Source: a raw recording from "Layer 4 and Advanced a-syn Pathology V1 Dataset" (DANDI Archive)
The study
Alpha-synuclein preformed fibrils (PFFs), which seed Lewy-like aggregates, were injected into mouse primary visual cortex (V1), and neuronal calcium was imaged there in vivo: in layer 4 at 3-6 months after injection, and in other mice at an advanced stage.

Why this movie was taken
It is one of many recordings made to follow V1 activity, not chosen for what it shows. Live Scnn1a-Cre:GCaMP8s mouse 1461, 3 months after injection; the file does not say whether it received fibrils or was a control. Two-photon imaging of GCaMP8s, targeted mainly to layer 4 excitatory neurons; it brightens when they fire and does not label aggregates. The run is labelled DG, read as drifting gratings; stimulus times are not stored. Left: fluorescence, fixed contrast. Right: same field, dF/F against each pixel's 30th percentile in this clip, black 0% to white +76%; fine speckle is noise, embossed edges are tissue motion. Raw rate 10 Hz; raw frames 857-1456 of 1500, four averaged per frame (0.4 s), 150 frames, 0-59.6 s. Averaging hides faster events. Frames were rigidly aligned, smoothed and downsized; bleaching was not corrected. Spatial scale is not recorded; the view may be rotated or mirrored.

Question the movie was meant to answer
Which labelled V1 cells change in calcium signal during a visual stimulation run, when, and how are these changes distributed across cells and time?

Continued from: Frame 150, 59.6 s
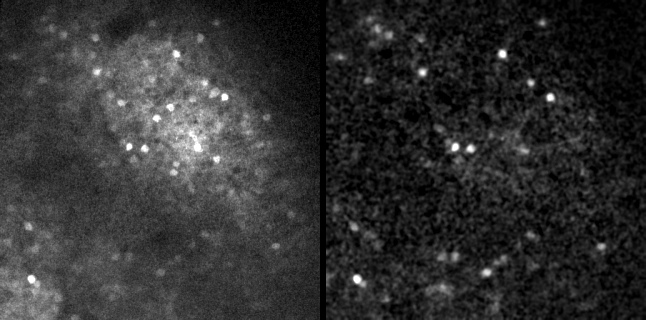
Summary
Layer 4 excitatory neurons of V1 receive thalamic visual input; their spikes admit calcium, which GCaMP8s reports as brightening that fades as calcium is cleared. Two kinds of activity overlap in this clip. Strong somatic activity is sparse and passes between small groups of cells: a central soma at 2.0 s, one flank soma firing twice at 8.0 and 10.0 s, a lull near 16.8 s, then a mixed group at 20.8 s. The lower-flank soma stays high from about 21 to 27 s. The upper-flank neighbour rises near 24 s, dips at 28 s and remains mostly bright to the end. The far-flank soma returns several times, including 21.2 and 38.4 s, and an outlying neuron bursts at 47.2 s. Two adjacent somata facing the smaller patch fire in turn at 57.6 and 59.2 s, when the active set is broadest. Beneath this, the diffuse signal swings by roughly 9% every 4.0 s across the field, most probably as neuropil paced by the repeating stimulus.

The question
The movie answers this partly. It shows which cells change and when: a few somata dominate most moments, membership changes over seconds, and individual cells range from bursts of one or two seconds to elevations lasting tens of seconds. The frames at 20.8, 38.4, 47.2 and 59.6 s show different but overlapping active sets, spread across both patches and outlying tissue. Rises against a falling field, such as the far-flank soma at 43.6 s, are the most secure. The four-second swing suggests that visual stimulation paces part of the signal: many somata also follow it after their surroundings are subtracted, the same period dominates four other grating runs of this dataset, and it is absent from a spontaneous run of this mouse a month later. Without stimulus times, the movie still cannot assign a grating direction to any burst, and it cannot test an alpha-synuclein effect with treatment unknown. Faint changes remain uncertain.

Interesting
1. The diffuse swing has a similar fractional size and the same phase over nearly all the field, with little change in sharp structure, so stray light or movement is unlikely to be its main source. In layer 2/3, neuropil responds to gratings more reliably than somata and is coherent over at least 200 µm (PMC5519560). I am confident of the rhythm, fairly confident of its neuropil origin. Stimulus times and blank trials would test it.

2. Two cells change unusually slowly. The isolated neuron in the smaller patch declines gradually from about 14 s to a minimum near 28–30 s and recovers to a high level by about 48 s. The upper-flank neighbour stays mostly high for about 35 s. This could mean changing drive or brain state, abnormal excitability, slow calcium clearance or, for the gradual change, focus drift. Cell-attached recording with running and pupil records would separate these, and aggregate staining could then test a link to pathology.

3. Neighbouring cells often fire out of step, as in the upper-flank cells and the pair offset by 1.6 s. Different tuning is plausible but unproven. Repeated grating trials would measure tuning, and single-cell optogenetic stimulation would test connection.

